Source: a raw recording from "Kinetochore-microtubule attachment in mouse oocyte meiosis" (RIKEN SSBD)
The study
The authors ask how the stability of kinetochore-microtubule attachments is regulated in space and time during meiosis I, and examine the roles of Aurora B/C kinase, bivalent stretching and kinetochore phosphorylation.

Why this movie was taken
It is one of a set of recordings made to follow Aurora B/C activity at chromosomes in living oocytes with an H2B-tagged FRET sensor. The archive says 500 nM AZD1152, an Aurora kinase inhibitor, was added 1.5 h after nuclear envelope breakdown. The frame of addition is not recorded, and it is unsure whether this oocyte was treated or is an untreated control. Left: confocal fluorescence, a maximum projection of 5 planes 5 µm apart; green is the donor channel and magenta the acceptor channel, so overlap looks white. They are scaled separately, so hue is not a calibrated ratio; bleaching is uncorrected. Right: transmitted light, middle plane. 47 frames, about 5.03 min apart, 0 to 231.3 min; 0.119 µm per pixel, field 30 µm. The meiotic stage at the first frame is not recorded. Whole-field jumps are probably microscope re-centring.

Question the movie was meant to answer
How do the two sensor channels at the chromosomes, and the chromosomes' arrangement, change over time, and is any change attributable to the inhibitor?

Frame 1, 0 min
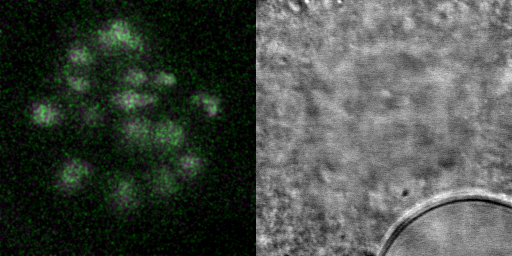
A mouse oocyte enters meiosis I with 20 bivalents, each a pair of homologous chromosomes held together by crossovers and cohesion. After nuclear envelope breakdown, microtubules form a spindle without centrosomes. It gathers the bivalents, then over hours pulls homologous kinetochores toward opposite poles and stretches each bivalent. In other work, Aurora B/C phosphorylates outer kinetochore proteins and weakens their grip on microtubules, allowing wrong attachments to be released. The H2B tag places the sensor on chromatin, so it reports the balance of kinase and phosphatase there. In the widely used Aurora sensor design, phosphorylation lowers FRET, raising donor relative to acceptor. AZD1152 should push the balance the other way, if this oocyte receives it.

The bivalents are now condensed but not aligned. About fifteen separate or partly overlapping chromatin masses spread across roughly 22 µm, with no plate; the rest probably overlap or lie outside the sampled planes. They occupy a smoother, granule-poor region of cytoplasm with no clear nuclear rim, which suggests early prometaphase, soon after envelope breakdown. Both sensor channels mark the chromatin, but their noisy mixture gives no activity level yet. The smooth, sharply bounded body nearby contains no chromosomes, so it is not the nucleus; it is possibly an oil droplet left by microinjection.

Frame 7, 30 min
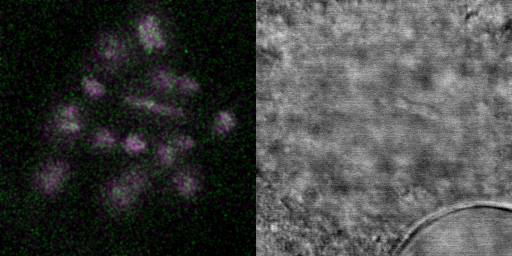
The bivalents are still being rearranged within the nuclear region rather than gathered into a plate. Individual masses shift by a few micrometres and change neighbours, but the group still spans roughly 22 to 23 µm, so any microtubule forces are not yet producing collective alignment. Near the centre, a thin chromatin bar about 7 µm long is distinct at 30 min, with a matching faint line in transmitted light. It is possibly a bivalent pulled from both ends, or two bivalents lying end to end. Its neighbours remain compact, and it may simply have come into focus.

The donor signal on chromatin weakens as the acceptor strengthens, starting with the first frames. The donor-to-acceptor ratio falls by about 45%, most of it by 20 min, on essentially all the masses. In the usual sensor design phosphorylation lowers FRET (PMC4798973), so this would mean a balance shifting from Aurora B/C toward phosphatase. Bleaching alone would not raise the acceptor. Acceptor maturation would, however, and it would also quench the donor, so it remains a real alternative; without a recorded addition time the shift cannot be assigned to AZD1152.

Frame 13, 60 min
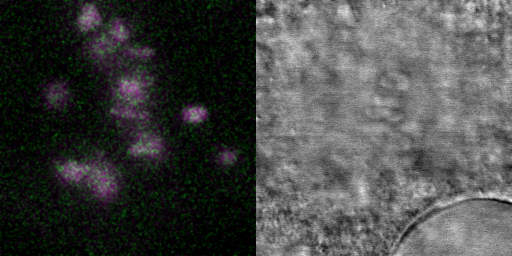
The bivalents are now congressing: the scattered group has narrowed into a curved band about 20 µm long. Most of the gathering comes between 30 and 40 min, and the band is tightest at about 50 min, when most chromatin lies within 10 µm across it compared with 17 µm at 30 min. In other mouse oocytes, chromosomes form a "prometaphase belt" around the young spindle, through arm-pushing motors and sliding along microtubules, before most kinetochores attach stably. This band is probably such a belt seen side-on, with the unlabelled spindle's axis running across it.

Alignment is incomplete and already slipping. From 40 min one bivalent stays well off each side of the band, and by 60 min another compact mass lies beyond it, so the spread has risen again to about 15 µm. That mass probably left the band's edge after 55 min, moving about 3 µm, as if attached toward one pole, though it could have come from another plane. The thin central bar shortens and thickens by 40 min, so it was not lasting bipolar stretch.

Acceptor signal still predominates on chromatin without a clear further shift, so congression proceeds with no detectable accompanying change in the sensor.

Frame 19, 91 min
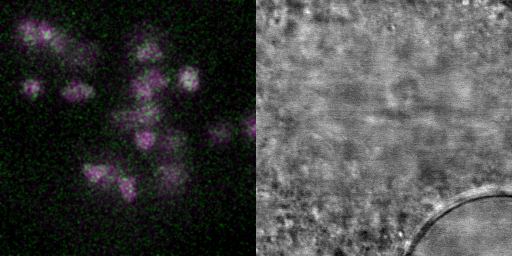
The bivalents lose much of their early alignment, so the band at 60 min was a temporary gathering rather than lasting congression. It loosens from about 65 min, and by 80 min the chromatin masses spread about 26 µm across the former band, compared with about 20 µm at 60 min. By 91 min a central column has partly re-formed, leaving outliers on both sides and one mass at the field's edge.

The side-to-side spread probably follows a lengthening spindle axis, with weakly attached bivalents drawn toward either pole, though tubulin is not labelled. Movement is reversible: a compact bivalent beside the band moves outward by about 5 µm until 70-75 min, then apparently returns about 6 µm toward the column between 80 and 91 min. That fits attachments being lost and remade, as error correction would produce, although motor pushing on the arms could also contribute.

Sensor balance on chromatin shows no sustained shift, so this loss of alignment cannot be tied to Aurora inhibition.

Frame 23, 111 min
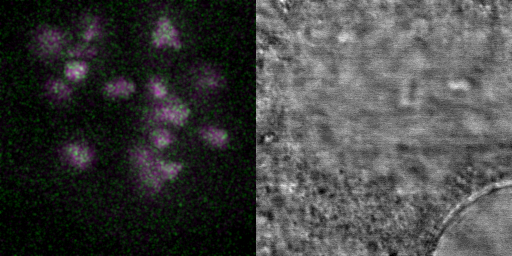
The bivalents keep exchanging places along the probable spindle axis without settling into a plate. On one side, the farthest mass draws in from about 13 µm to 6-7 µm from the central column, if it is the same mass throughout. On the other, a bivalent separates from the column's end after 101 min and lies about 9 µm from its former neighbours by 111 min, having moved too far for stage drift. Inward and outward movement together fit individual attachments being made and lost, rather than the whole spindle contracting, though the side-to-side spread falls from about 28 to 23 µm.

Most masses stay compact, so sustained bipolar stretch is not evident.

The balance of donor and acceptor shows no lasting shift. If filming began soon after envelope breakdown, inhibitor added at 1.5 h would arrive around now, and the early donor loss would precede it; both inferences rest on the unrecorded starting stage.

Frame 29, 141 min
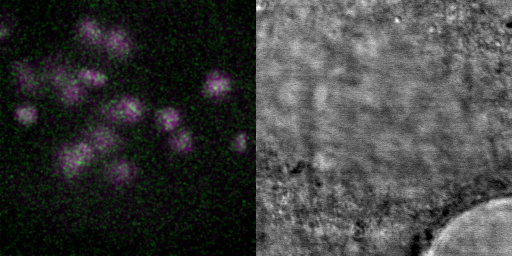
The bivalents are still being redistributed along the probable spindle axis, and no plate has formed. One bivalent on the side with more outliers travels about 6 µm further out between 116 and 121 min and leaves the field by 126 min, while its neighbours shift much less. That speed and independence suggest microtubule-driven poleward movement on a one-sided attachment. From 126-131 min, several masses separate on the opposite side, and by 141 min two lie roughly 12-15 µm from the loosened column, compared with 6-7 µm for the farthest there at 111 min. The narrowing to 23 µm was therefore temporary: chromatin now reaches both field edges, so its full spread is unknown.

A longer spindle with unstable attachments would explain this, though spindle tilt or motor pushing could contribute. Most masses remain compact, so lasting bipolar stretch is not evident.

Neither sensor channel shows a sustained relative shift above noise. Failed alignment could follow from uncorrected attachments after Aurora inhibition, but similar instability preceded 111 min, so this movie does not show a drug effect.

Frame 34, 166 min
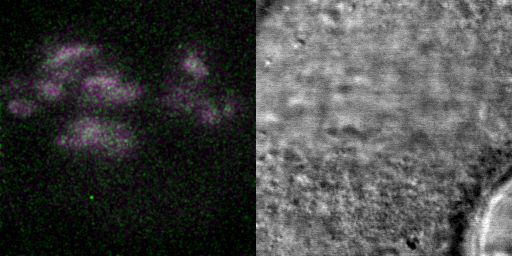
The bivalents are still not forming a plate; instead they sort into two unequal groups along the probable spindle axis. Between 141 and 151 min, the distance between the main group and its nearest neighbours on the sparse side grows from about 5 to 8 µm, and it then stays near that value. The sparse group, about four masses, draws together as its members move both inward and outward. That suggests capture near a shared spindle region, perhaps one pole, but not anaphase: separation is unequal, and other masses remain scattered.

In the main group, neighbouring masses merge by 151 min, and by 166 min three form blurred bands 6-9 µm long, running roughly along the axis. Bivalents pulled lengthwise could produce this, but overlapping bivalents, spindle tilt or motion blur are equally possible, so stable bipolar stretch is not established.

Clustering toward one pole would fit uncorrected attachments after Aurora inhibition, but neither sensor channel shows a convincing relative shift.

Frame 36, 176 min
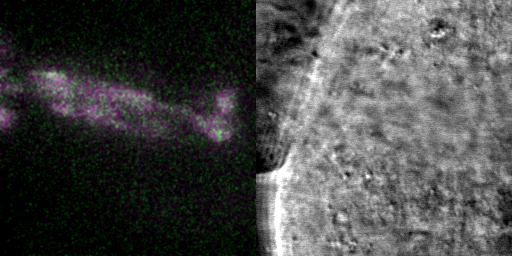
The bivalents are being drawn out along the probable spindle axis, and the chromatin becomes one long strand bundle rather than a plate. By 171 min the main group's masses form parallel bands about 12-15 µm long. By 176 min they have fused into a tapering bundle joined to the sparse group by a thin bridge, so the gap has closed. Two successive frames of parallel elongation strengthen the case for lengthwise pulling over blur, though overlap or spindle rotation into the image plane could still contribute. Anaphase starting with homologues still linked or lagging would explain this; orderly separation into two equal groups is not visible.

The chromatin also shifts toward a cell boundary, which advances faster than the chromatin as the field jumps. Some masses now overlie the region beyond that line, possibly within a cortical bulge or nascent polar body, or simply at other depths.

Donor brightening at the bundle's ends is near noise, so no Aurora change is established.

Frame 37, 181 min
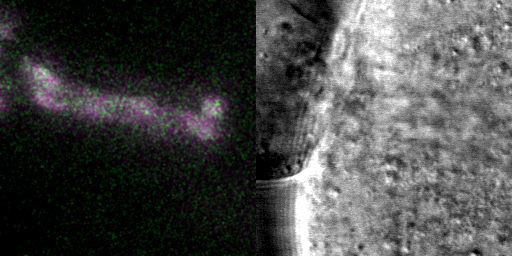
The chromatin is packing into a single continuous strand, now about 24 µm long. Its middle narrows from roughly 5 to 3-4 µm while its length barely changes, and the thin bridge to the sparse group thickens. The remaining bivalents or separating homologues therefore seem to be drawn together within one spindle, although tilt could contribute. Small broader masses at both ends, joined by unbroken chromatin, would fit attempted anaphase in which homologues stay linked or lag. A plate seen edge-on is less likely, given the earlier lengthwise bands, but without labelled microtubules it is not excluded.

The oocyte boundary moves about 2-3 µm relative to the chromatin, so the strand's outer end now lies roughly 5 µm beyond it. The rounded region there meets the oocyte at a sharper notch, as a forming polar body would, but only one side is visible and overlap in depth remains possible.

Both sensor channels brighten as chromatin packs. Donor has also gained about 10-15% relative to acceptor on chromatin since 141-156 min. That is far smaller than the early loss, and packing or a changed background could produce it, so it is not good evidence of renewed Aurora activity and gives no link to AZD1152.

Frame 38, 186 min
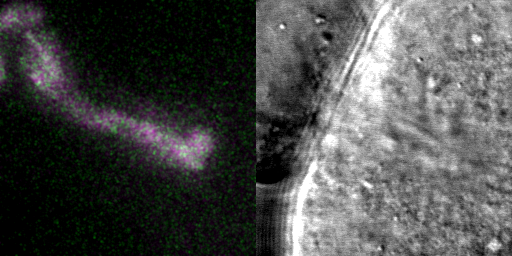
The oocyte seems to be in a faulty anaphase I, pulling chromatin both ways while still joined by a bridge. The strand's middle thins from about 4 to 2.5-3 µm, while a broader mass persists at each end and end-to-end length grows to about 26 µm. Spindle elongation on homologues that remain linked or lag would do this. The thinning makes a plate seen edge-on much less likely.

The oocyte's margin straightens into closely paired lines, as expected where a polar body presses against it. The chromatin crosses that margin, with about 10 µm now beyond it, plus further masses at the field's edge. This strengthens the case for polar body formation with chromatin in the cleavage path, but a closed furrow is not visible and overlap in depth remains possible.

Lagging chromatin would fit Aurora B/C inhibition, but also unstable attachments from other causes. The sensor channels show no convincing shift.

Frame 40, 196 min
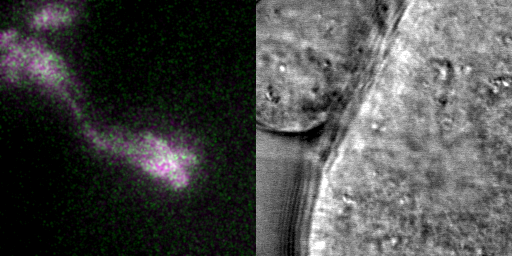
The oocyte is dividing its chromatin into two groups across the polar body boundary, which makes anaphase I the best reading. By 191 min the strand dims and narrows between the groups. By 196 min its thinnest part is roughly 1.5-2 µm wide, down from 2.5-3 µm, while the oocyte-side chromatin gathers into a broader terminal mass. The groups' centres stay about 20 µm apart, so chromatin is clearing from the middle without much further separation, as when trailing arms or lagging homologues catch up.

The narrowest point lies at the closely paired margins of oocyte and polar body, and the polar body now shows a sharply rounded edge around granular cytoplasm. Furrow ingression probably squeezes the bridge there, though complete closure is not visible. One mass remains separate on the polar body side.

The persistent bridge suggests linked or slow homologues. Without a convincing sensor shift, neither it nor the apparently advancing cleavage reveals whether AZD1152 was present.

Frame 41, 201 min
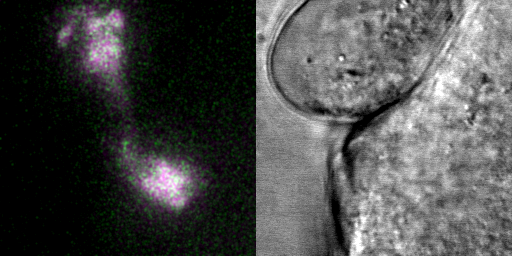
The oocyte is nearing the end of anaphase I, with most chromatin collected into one group in the oocyte and another in the polar body. The group in the oocyte rounds up to about 6-7 µm across, and the polar body group is also more compact, while their centres stay about 18 µm apart. Trailing arms or lagging homologues are therefore probably being drawn into the groups without further spindle elongation. The bridge's middle is now very faint, but a dim link still meets the cleft, so chromatin may not have cleared it.

The polar body now shows a smooth rounded edge, and a curved dark cleft separates it from the oocyte cortex, as continued furrow ingression would produce. A focus change sharpens this view, and closure is not shown. Chromatin and boundary turn the same way, the chromatin more, so the polar body probably swings about its neck. A small mass remains apart inside it.

Neither sensor channel shifts convincingly, so AZD1152's presence stays undecided.

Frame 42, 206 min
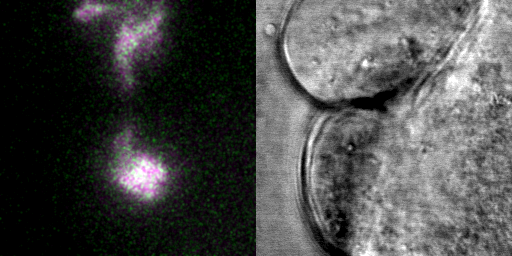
The oocyte appears to be clearing chromatin from the cleavage site, ending anaphase I with some chromatin on each side. The dim bridge at 201 min gives way to a gap of about 4 µm with almost no signal, lying at the dark cleft between oocyte and polar body. Faint tails still point toward each other across it, as retracting arms or trailing homologues would. A very thin thread, or one outside the sampled planes, could persist, and sealing of the furrow is not shown. If the gap is real, the links noted earlier were slow to resolve rather than permanent.

The two sets now differ: the oocyte's stays compact and bright, while the polar body's changes from a dense mass into dimmer, branched strands, with an elongated mass apart. Loss of spindle organisation could loosen it, but rotation, depth and cropping could contribute. The oocyte cortex bulges into a rounded shoulder beside the cleft, probably through continued furrowing, though focus also changes.

Both sensor channels brighten in the oocyte's packed chromatin, without a clear relative shift.

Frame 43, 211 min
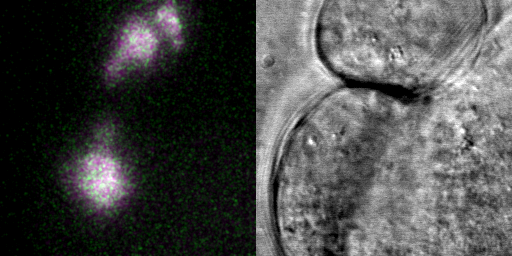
The oocyte keeps its two chromatin sets apart, so late anaphase I is holding and the gap seen at 206 min is probably real. About 4-5 µm with almost no signal still separates the facing tails and lies over the cleft between oocyte and polar body. The sets' centres remain roughly 16-17 µm apart, so the spindle adds little further separation.

The polar body's chromatin is again a compact mass with a short tail and a smaller clump beside it. The branched strands at 206 min were therefore more likely a changed view than lasting loosening. The clump now lies on the opposite side, which fits continued turning of the polar body, but its identity is uncertain.

The oocyte's chromatin looks dimmer and softer-edged, probably through depth, so its brightening was not sustained. The oocyte shoulder and polar body curve smoothly into the cleft, as furrowing would produce, though abscission is not visible. Donor seems slightly stronger on the oocyte's set, but within noise; no Aurora change is established.

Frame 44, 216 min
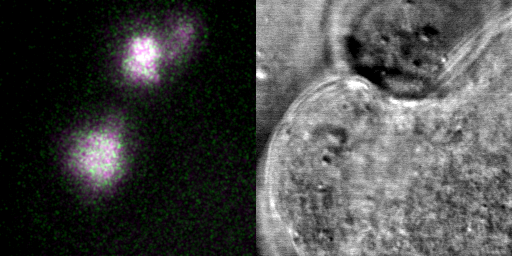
The oocyte and polar body keep their chromatin apart, but the two sets now sit closer together: their centres are about 13 µm apart, down from about 17 µm. The polar body has probably settled or turned against the oocyte, since its lower margin now nests in a concavity beside the rounded oocyte shoulder, and its outer edge has shifted about 3 µm relative to the oocyte's. Spindle pulling may have eased, or the polar body may be starting to be drawn back. Tilt into depth would also shorten the apparent distance, and a focus change alters these edges.

The polar body's main mass loses its tail and tightens to about 4-5 µm across, with the dimmer clump still beside it. The oocyte's set also largely loses its tail, through retraction of trailing arms or the same change of view. Nearly signal-free space still spans the cleft, supporting resolution of the bridge, but abscission is not visible.

The polar body's main mass brightens in both channels, as packing or better focus would produce. No convincing Aurora shift appears.

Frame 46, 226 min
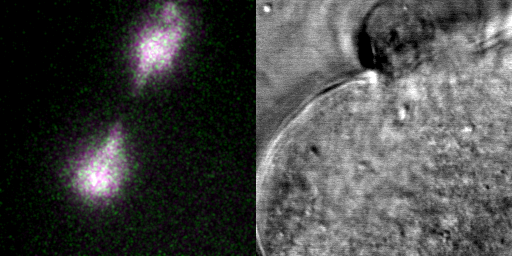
The oocyte and polar body seem to be losing the furrow between them. The oocyte's rounded shoulder flattens, and the polar body's lower margin is no longer traceable beyond a short cleft: the paired margins that separated the two cells now survive only farther along, and granular cytoplasm fills the space between. This suggests that cytokinesis is failing and the furrow relaxing. A change of focal plane could also hide the margin, so regression is probable rather than shown.

The two chromatin sets are again drawn out toward each other. Their centres move from about 13-14 to 16 µm apart, mostly after 221 min, and each set regains a tapered tail pointing at the other. A quick return to nearly the earlier spacing suggests that the shortening was largely tilt, and that the polar body has swung back. The opposed tails fit a common spindle axis, or a thread too thin to detect under tension. Still, about 4 µm between their tips stays almost signal-free. The polar body's clump now merges with its main mass.

Neither sensor channel shifts convincingly.

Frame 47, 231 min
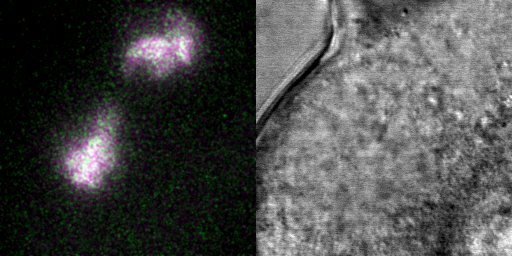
The oocyte now probably holds both chromatin sets in one cytoplasm, because the polar body seems to be withdrawn as the movie ends. The deep cleft opens into a shallow bend, the margin that ran between the two cells at 216-221 min is gone, and granular cytoplasm appears continuous beneath both sets. A focus change or tilt could still hide a remaining boundary. In other mouse oocytes, polar bodies that start to form and are then retracted are typical when Aurora B/C is blocked, including by AZD1152 (PMC3937256), and another oocyte of this set forms a clear polar body, then brings its two chromatin sets back together within about half an hour.

Here the sets stay apart. Their centres are still 15-16 µm apart, with roughly 4 µm of weak signal between them, so the bridge shows no sign of returning. The set assigned to the polar body turns from a tapered mass into a bar about 8 µm long lying across the former axis. Its tail no longer faces the oocyte's set, which argues against both tails being held by a tense thread. Rotation or regrouping of chromosomes could explain this; a meiosis II plate is not established.

Overall, chromatin separated after prolonged misalignment, and cytokinesis probably failed. The sensor shows the large early donor loss and later only a small donor gain as chromatin packed. The division defects fit Aurora B/C inhibition, but the movie does not record that this oocyte received AZD1152.

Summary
In meiosis I, a spindle must attach homologous kinetochores to opposite poles before homologues separate. Aurora B/C normally helps release wrong attachments. At 0 min this oocyte held about fifteen scattered chromatin masses, probably most of its 20 bivalents in prometaphase. They gathered into a curved band, tightest at about 50 min, then dispersed from 60-65 min. Until 141 min, individual masses moved inward and outward, as expected if attachments were repeatedly lost and remade, and no compact plate was seen. Unequal groups formed by 166 min, and by 176-181 min the chromatin became a strand about 24 µm long. Its middle thinned from 186 to 201 min as chromatin collected at each end, and a nearly signal-free gap appeared at 206 min. This is best read as a faulty anaphase I with slow or linked homologues. A rounded polar body formed by 201-211 min, but its boundary with the oocyte disappeared between 221 and 231 min. Two chromatin sets remained, and cytokinesis probably failed.

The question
The movie answers partly: it describes the chromosomes' behaviour well, but not the inhibitor's effect. The donor-to-acceptor ratio on chromatin fell by nearly half, mostly in the first 20 min, with donor falling and acceptor rising, and then stayed nearly flat to about 156 min. Bleaching alone does not explain that. Reduced Aurora B/C phosphorylation would, but so would acceptor maturation. The three other recordings of this set show no comparable early fall, which argues against one shared drug addition as its cause, although it is not known whether they shared a dish. On-chromatin donor later regained about 10-20% as chromatin packed (161-221 min). Smaller gains accompany packing in the other oocytes, and the whole-field ratio stays flat, so this is weak evidence of Aurora activity. None of the four oocytes shows a clear, lasting plate before its chromatin packs or separates, so none serves as a normal control. Misalignment and a retracted polar body match reported Aurora B/C inhibition, including by AZD1152 (PMC3937256), so treatment is plausible. Treatment, addition time and starting stage remain unrecorded, so nothing can be firmly assigned to AZD1152. Background-corrected ratios and a matched untreated control are needed.

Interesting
First, the oocyte apparently entered anaphase without a visible plate (141-186 min). If filming began within about 1.5 h of envelope breakdown, this is hours earlier than usual in mouse oocytes and could mean a weakened spindle checkpoint; strong Aurora inhibition can bypass that checkpoint (PMC3937256). Confidence is moderate for the missing plate, low for the cause. Imaging Mad2 and securin from envelope breakdown, with and without drug, would test it.

Second, chromatin bridged the division site for at least 15 min before a gap appeared (186-206 min). Homologues may have stayed linked by cohesion or DNA entanglement, or simply lagged. Confidence is fairly high for the bridge, low for its origin. Labelled kinetochores, and separase or topoisomerase II perturbation, could distinguish these.

Third, the cleft opened after the chromatin separated (221-231 min), probably because the furrow regressed and left both sets in the oocyte. Another oocyte of the set (L20) forms a polar body at about 166-196 min, and its two chromatin sets then come back together by 211 min. Confidence is moderate here, because focus or tilt could hide a boundary. Full-depth membrane imaging over several more hours would decide.

